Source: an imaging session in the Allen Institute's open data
# A 4 Hz rhythm, cued by the film, weakens visual responses in the cortex of a resting mouse

About ten times a minute, while this mouse sat still watching films, the upper layers of its primary visual cortex changed what they were doing. Activity dropped, and neurons at every depth pulsed together about four times a second. Roughly a second later they resumed their full responses to the screen. These bouts filled a sixth of the time at rest and cut the cells' best visual responses by 40 to 45%. Particular moments of a film brought them on again and again, yet the same moments failed to do so when the mouse was running.

The film therefore acted on this circuit in two ways. It selected which neurons fired, and it influenced when the whole population slipped into a state that represented the film less well. All measurements below come from one session in one mouse. Published work and guesses are marked as such.

## The circuit and the experiment

Primary visual cortex receives signals from the eye through the thalamus, chiefly in layer 4. Layer 4 drives layers 2 and 3, where excitatory neurons and a minority of inhibitory ones recombine those signals for other cortical areas. Above them lies layer 1, which holds dendrites, long-range axons and a thin scatter of inhibitory cells.

The mouse, a five-month-old male, made the fast calcium indicator jGCaMP8s in neurons of all classes, tethered to ribosomes to concentrate it in cell bodies. A two-photon microscope followed 2,528 neurons in a column 400 µm wide, at eight depths from 40 to 320 µm. This spans layer 1 and layers 2/3, and perhaps reaches the top of layer 4. Each depth was sampled 9.5 times a second. Because pairs of depths were visited in turn, the column as a whole was sampled 38 times a second, fast enough to reveal the rhythm. Activity is given as the fractional rise in fluorescence (ΔF/F) or as firing inferred from it.

The session was passive, with no task or reward. Over 76 minutes the mouse saw 55 clips once each and, midway through, one 81-second film 20 times in a row. It was head-fixed on a disc, and was still for 87% of the time and running for 9%. The films themselves and pupil measurements were not available.

## At rest, the column beats as one

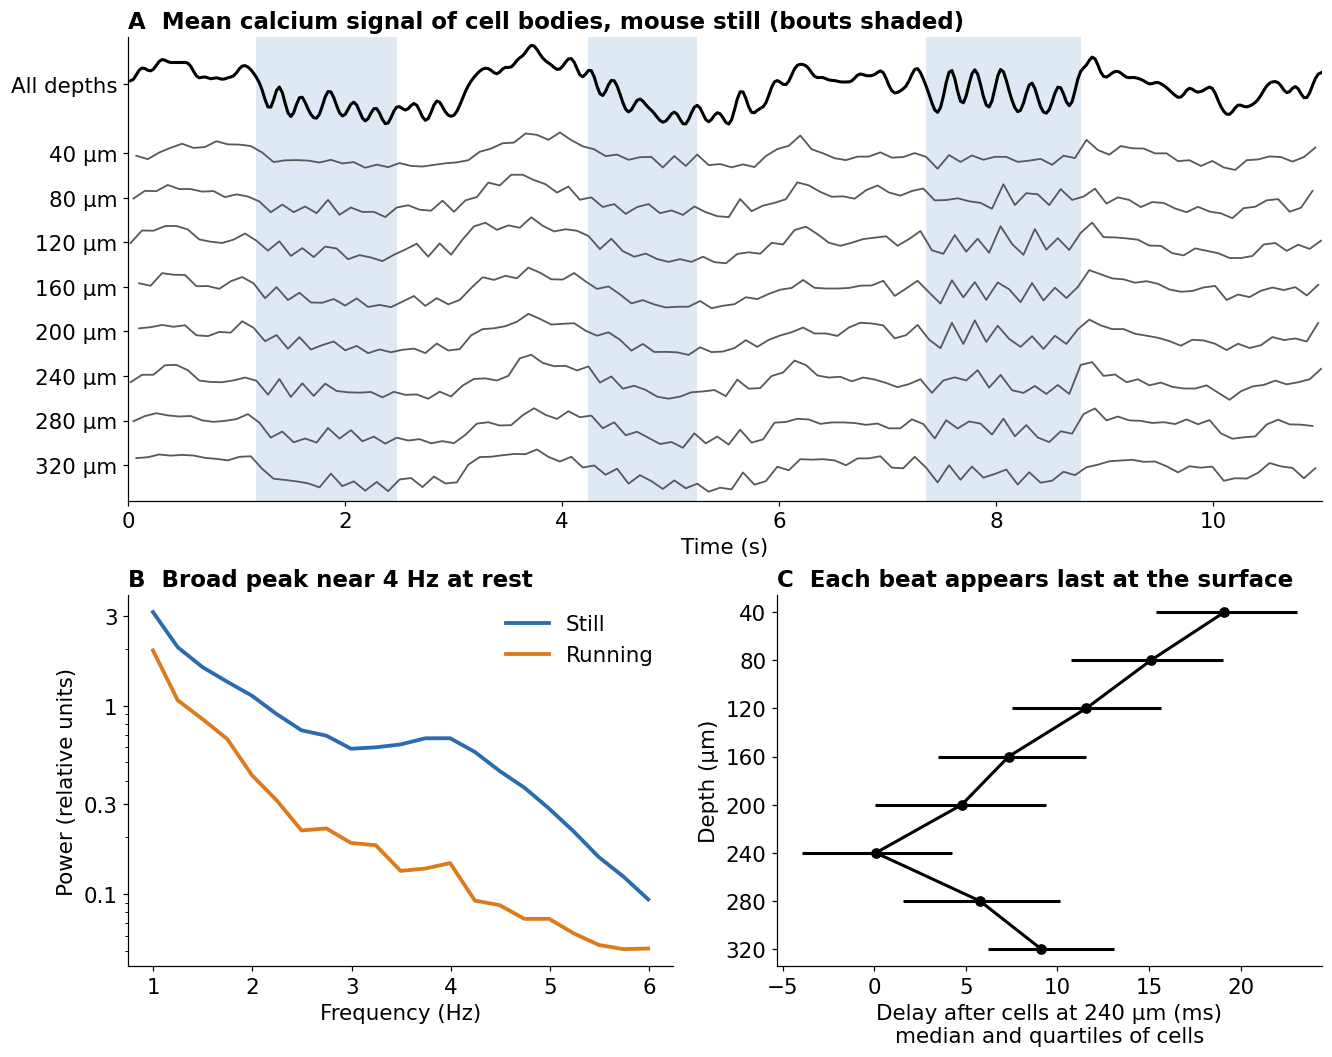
Panel A shows three clear bouts, a bout being at least three deep troughs in quick succession in the column's pooled signal. The session held 645 of them. The median bout lasted 0.9 seconds and ran at 4.2 Hz, and the longest lasted 3 seconds. Bouts occupied 16% of still time and 0.3% of running time, and stricter or looser definitions gave 6 to 21% of still time. These counts are only descriptive, since bouts grade into weaker ripples and noise with the same spectrum yields at least as many. The firmer evidence for a rhythm is a peak near 4 Hz at rest, when cell bodies carried 4.4 times more power between 3 and 5.5 Hz than during running (panel B).

More than 99% of neurons followed the beat, and none of these was in opposite phase. Some of that unanimity may be stray light from neighbouring tissue, but cell bodies oscillated about twice as strongly as their surroundings, and 90% still followed the beat with the surrounding light fully subtracted. Brain movement is an unlikely source. Some twenty bright, inactive specks near the surface should flicker if the tissue shook, and their modulation was only about an eighth of the neurons'.

Each beat had an order in depth (panel C). Neurons at 240 µm led, those at 120 µm followed about 12 ms later, and layer 1 came last, at 19 ms. The microscope imaged 120 and 240 µm at the same instant, so that delay does not arise from scanning order. Nor is it peculiar to the rhythm: the same two depths were 12 ms apart between bouts and 15 ms apart during running. It may reflect the ordinary climb of activity from the input layer, although the deepest cells, at 320 µm, lagged those at 240 µm by 9 ms. Differences in calcium handling between cells could also produce delays this small.

Electrical recordings have described a 3–6 Hz rhythm in the visual cortex of immobile mice, strongest in layer 4 and proposed as a counterpart of the primate alpha rhythm (Senzai and colleagues, Neuron 2019). Other work ties it to the loop between thalamus and cortex (Nestvogel and McCormick, Neuron 2022), although its origin is disputed. Given their frequency and their disappearance with movement, the bouts here are probably that rhythm.

## The film decides when bouts are likely

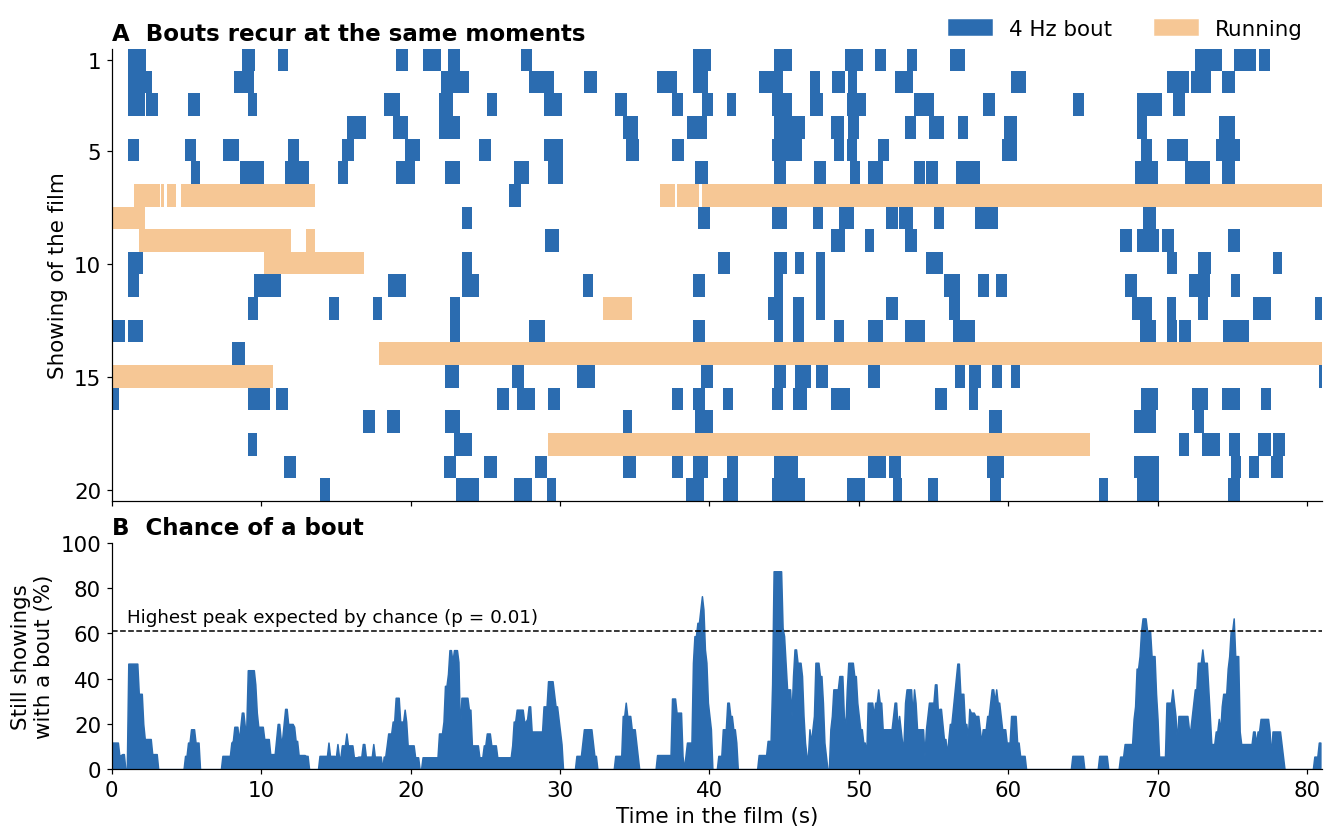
Bouts lined up across showings of the repeated film. At 44.5 seconds the column was in a bout on 14 of the 16 showings in which the mouse was still, and at 39.5 seconds on 13 of 17. Between about 61 and 66 seconds only one of 17 still showings contained a bout, although average firing there was ordinary. The time course of bout probability agreed between odd and even showings with a correlation of 0.61. Shifting the showings in time at random never gave more than 0.28 in 1,000 tries.

The neurons might simply have been following a 4 Hz flicker or camera shake. That could be true at 44.5 seconds, where 73% of the power in that band repeated as the same waveform from showing to showing. Two observations argue against it as the main explanation. Over the whole film only 18% of the power repeated in this way, and the remainder still waxed and waned at consistent moments. And the mouse ran through 187 seconds of the film, of which 18% should have been spent in bouts if the pictures alone were responsible. Almost none was.

Stimuli made familiar over several days are known to evoke 5 Hz oscillations in this area (Journal of Neuroscience 2021, PMC8018737), but twenty showings in half an hour built up no such effect. Bouts fell from 22% of still time in the first six showings to 17% in the last six that were largely free of running. They also filled 13% of still time in the once-shown clips beforehand and 16% afterwards.

The likely arrangement is that rest leaves the circuit able to oscillate, and certain changes in visual input tip it over. Which changes do so cannot be established without the pictures.

## During a bout, neurons say the same thing more faintly

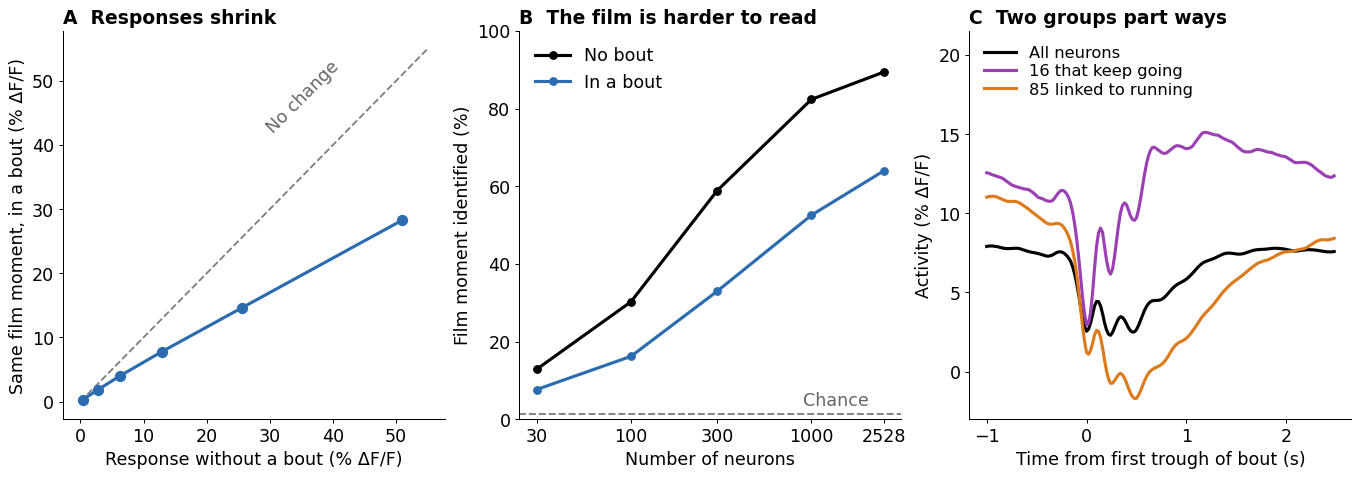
Because a given moment of film came sometimes with a bout and sometimes without, the resting cortex can be compared with itself under the same stimulus. Inferred firing was 35% lower during bouts, and it was lower in 87% of neurons. Defining bouts by their peaks or their amplitude instead of their troughs gave reductions of 27% and 36%.

Neurons largely kept their preferences and lost gain (panel A, which groups film moments from each cell's least to most preferred). At their best moments, identified on separate showings, responses fell from 51% to 28% ΔF/F, and they still fell by about a third with the surrounding light fully subtracted. Moderate responses shrank in similar proportion. Average firing fell most at the two ends of the column, by 47% at 320 µm and by about half in layer 1, against 18% at 80 µm. The best responses lost a third or more at every depth.

The population lost information as a result (panel B). Outside bouts, a tenth of a second of inferred firing identified the moment in the film, to within half a second, 89% of the time. During bouts at the same moments it did so 64% of the time, where chance is 1.4%. A thousand neurons in a bout did slightly worse than 300 outside one. Quiet spells without the rhythm cost less: for moderate dips in activity of similar size, accuracy was 85% without a bout and 61% with one. Read from fluorescence, which retains a trace of the preceding moments, the cost of a bout was smaller, from 97% to 85%.

Intracellular recordings have also found that visually evoked 3–5 Hz oscillations reduce the responsiveness of cortical neurons (Einstein and colleagues, Journal of Neuroscience 2017). A plausible mechanism is that each cycle imposes a pause during which visual input struggles to bring cells to threshold. The volleys between pauses still carried the film, identifying the moment about two-thirds of the time. Whether the mouse saw less well during bouts was not tested.

## Small, scattered groups meet the rhythm differently

Most of a neuron's variation from showing to showing was its own. The average pair shared these fluctuations with a correlation of 0.040, or 0.032 with bouts excluded. The strongest common fluctuation moved 99% of cells in the same direction and partly tracked the bouts, but it accounted for only 5% of the variability.

Beyond that common signal, 14% of neurons fell into 20 groups of ten or more that fluctuated together. On showings not used to find them, members of a typical group still correlated at 0.17, against zero for pairs in general once the common signal is removed. A typical group spanned five of the eight depths. Its members also tended to prefer the same film moments (correlation about 0.3), so shifts of gaze could bind some groups together.

Two groups stand out (panel C above, which shows bouts during the once-shown clips). The largest had 85 members, including 16 in layer 1, and was strongly engaged by running. Its cells were active much of the time, unlike the brief, rare firing of most neighbours. During bouts their fluorescence fell to baseline, and it recovered more slowly than that of the population.

Another 16 cells were also active much of the time but kept going. They lay within 160 µm of the surface, though a looser grouping takes in a few deeper ones. They dropped with the rest at the first trough, then climbed with each beat. During bouts they averaged 110% of their usual signal, while the population fell to 45%. They followed the rhythm twice as tightly as the typical neuron and about 9 ms behind their neighbours. The group was not uniform, since only ten of its members actually increased their activity.

Sustained, broadly tuned activity is typical of inhibitory neurons. My guess is that these are two inhibitory populations, one supported by arousal and one recruited by each excitatory volley. Nothing in this recording identifies their type.

## Layer 1 follows running quickly, and the rhythm returns slowly

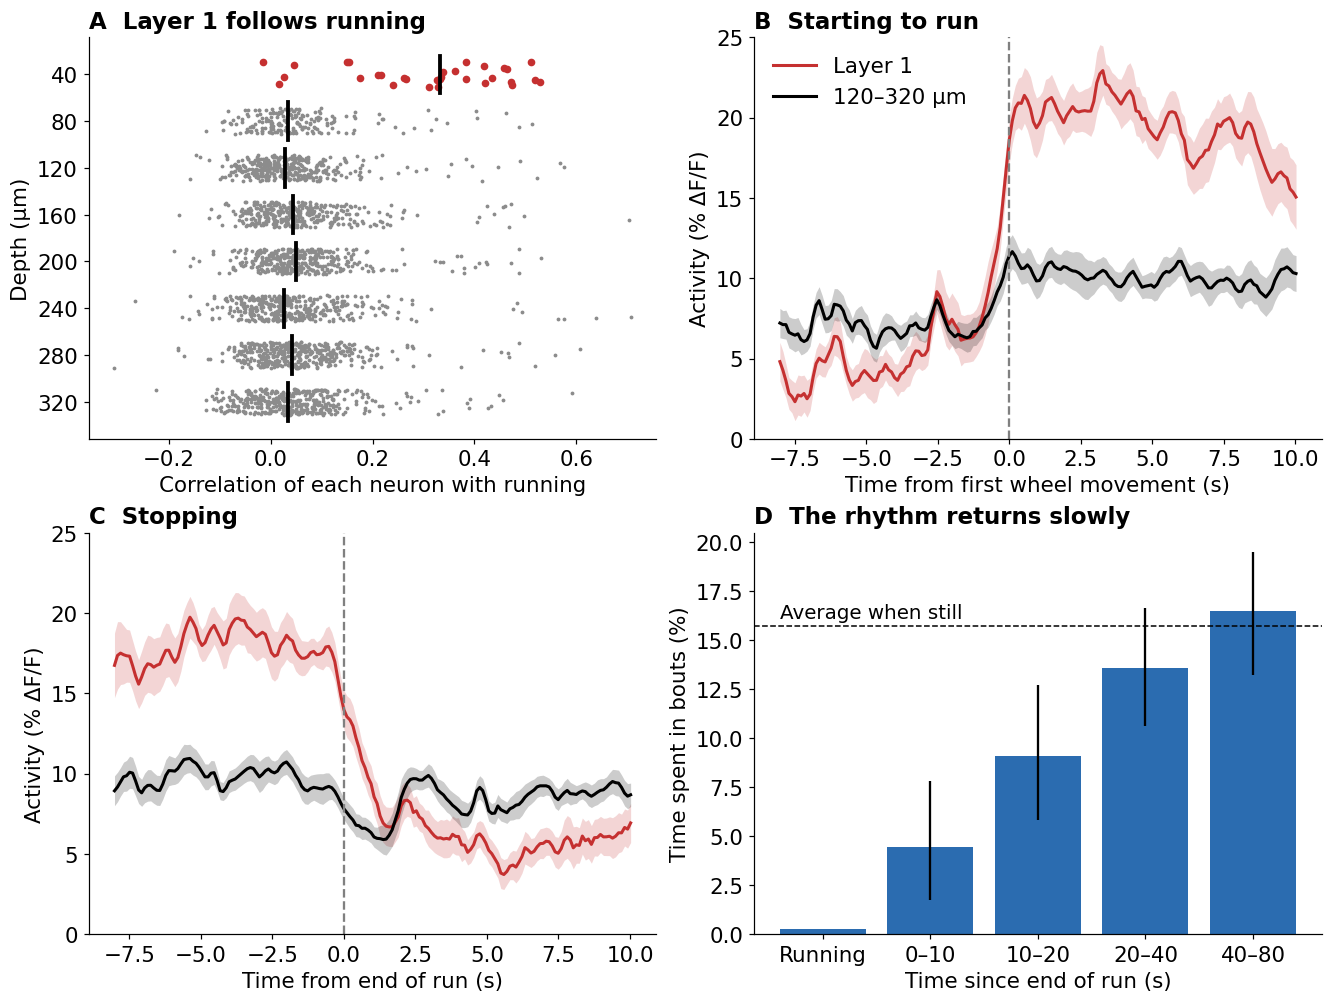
The 31 clear cell bodies in layer 1, presumably inhibitory given their position, behaved very differently from the cells below. Twenty-seven were significantly more active during running and none was significantly less active. Their median correlation with running was 0.33, against 0.04 at depths of 120 µm and more (panel A). Nineteen of the 31 exceeded 0.3, which only 3% of the deeper neurons did. They also responded to the film, but more broadly than deeper cells.

Their mean signal rose from 5% ΔF/F at rest to 18% during running, while deeper cells went from 7% to 10%. In 15 of 17 starts from prolonged rest, layer 1 was already rising in the second before the disc moved, and on average deeper cells began their smaller rise then too (panel B). The inactive specks in layer 1 dimmed slightly during running, which argues against an optical cause. In auditory cortex, layer 1 neurons receive cholinergic and long-range input and inhibit the distal dendrites of pyramidal cells (Abs and colleagues, Neuron 2018). Similar input could announce movement here.

Layer 1 lost most of its extra activity within two seconds of a stop (panel C), but the rhythm stayed scarce much longer (panel D, with 95% intervals). Across 23 runs, bouts filled 4% of the first ten seconds of rest, 9% of the next ten and 14% of the following twenty. Ongoing layer 1 firing is therefore unlikely to be what holds the rhythm off. A slowly fading arousal signal, perhaps acting in the thalamus, is a better guess, although Einstein and colleagues saw their oscillations about as often at high arousal as at low.

Running did more than remove bouts. At matched film moments it raised inferred firing across the column by 41% over rest, and still by 32% over bout-free rest. It did not clearly change how well the film could be read. Over a 29-second stretch that the mouse ran through three times, accuracy was 79%, against 75% for bout-free rest, with each state judged from three of its own showings.

## Neighbours share the rhythm but hardly share preferences

Virtually every neuron carried some repeatable signal about the film. The median cell's response correlated at 0.26 between single showings and exceeded half its peak for only 1.7 of the 81 seconds. Reliability rose from 0.18 at 80 µm to 0.32 at 240 µm, the depth whose signal also came earliest, and fell to 0.26 at 320 µm. Image quality explains part of this, because among the brightest cells the rise was only from 0.29 to 0.35.

Position said almost nothing about preference. A neuron's average response matched its own on other showings with a correlation of 0.85. It matched a neighbour 20–40 µm away at 0.06, and a cell more than 300 µm away at 0.05. Cells 80 µm or more apart in depth showed the same faint trend, matching at 0.045 when stacked above one another and 0.033 when far apart sideways. Only cells within 20 µm in the same plane stood out, at 0.09, and they can share light.

Preference predicted shared variability far better than distance did. The 0.4% of pairs with closely matching responses (correlation above 0.5) fluctuated together at 0.14, against 0.03 for pairs with opposed responses. This fits anatomical evidence that similarly tuned neurons connect preferentially (bioRxiv 2023, PMC10054929). Small eye movements would also make such cells vary together.

## Preferences hold for half an hour

Among showings watched at rest, a cell's responses correlated at 0.38 when one or two showings apart and at 0.36 when 20 to 26 minutes apart, on a half-second time scale. The decline was marginal (p = 0.06). After allowing for trial-to-trial noise, early and late response profiles had a median similarity of 0.91, and only 1% of reliable cells fell below 0.5. Peaks did trade places: a cell's single best moment was the same early and late in 43% of neurons, against 54% for interleaved sets of showings.

Differences between showings were mostly unrelated to elapsed time. The first showing resembled the second at 0.37, the fifteenth at only 0.27 and the nineteenth at 0.43. Recurring states of gaze or arousal would explain that better than steady rewiring. Overall activity changed more than 1.5-fold in 22% of neurons, but those changes tracked each cell's resting brightness, so a slow shift of focus, about 5 µm over the session, may be responsible. Responses to natural films are known to drift over weeks (Nature Communications 2021, PMC8397766), and little of that was evident within this half hour.

## What this suggests

In this mouse, what each neuron preferred was sparse, individual and fairly stable. How strongly it could express that preference changed from second to second with a state shared by the whole column. Because the film helped to time that state, averaging over showings does not entirely remove it. The overall distortion was small, since a typical neuron's average response with bouts included matched that without them at 0.98. At the few most bout-prone moments, however, a dip in a resting neuron's response may say more about the circuit's tendency to oscillate than about that neuron's own selectivity.

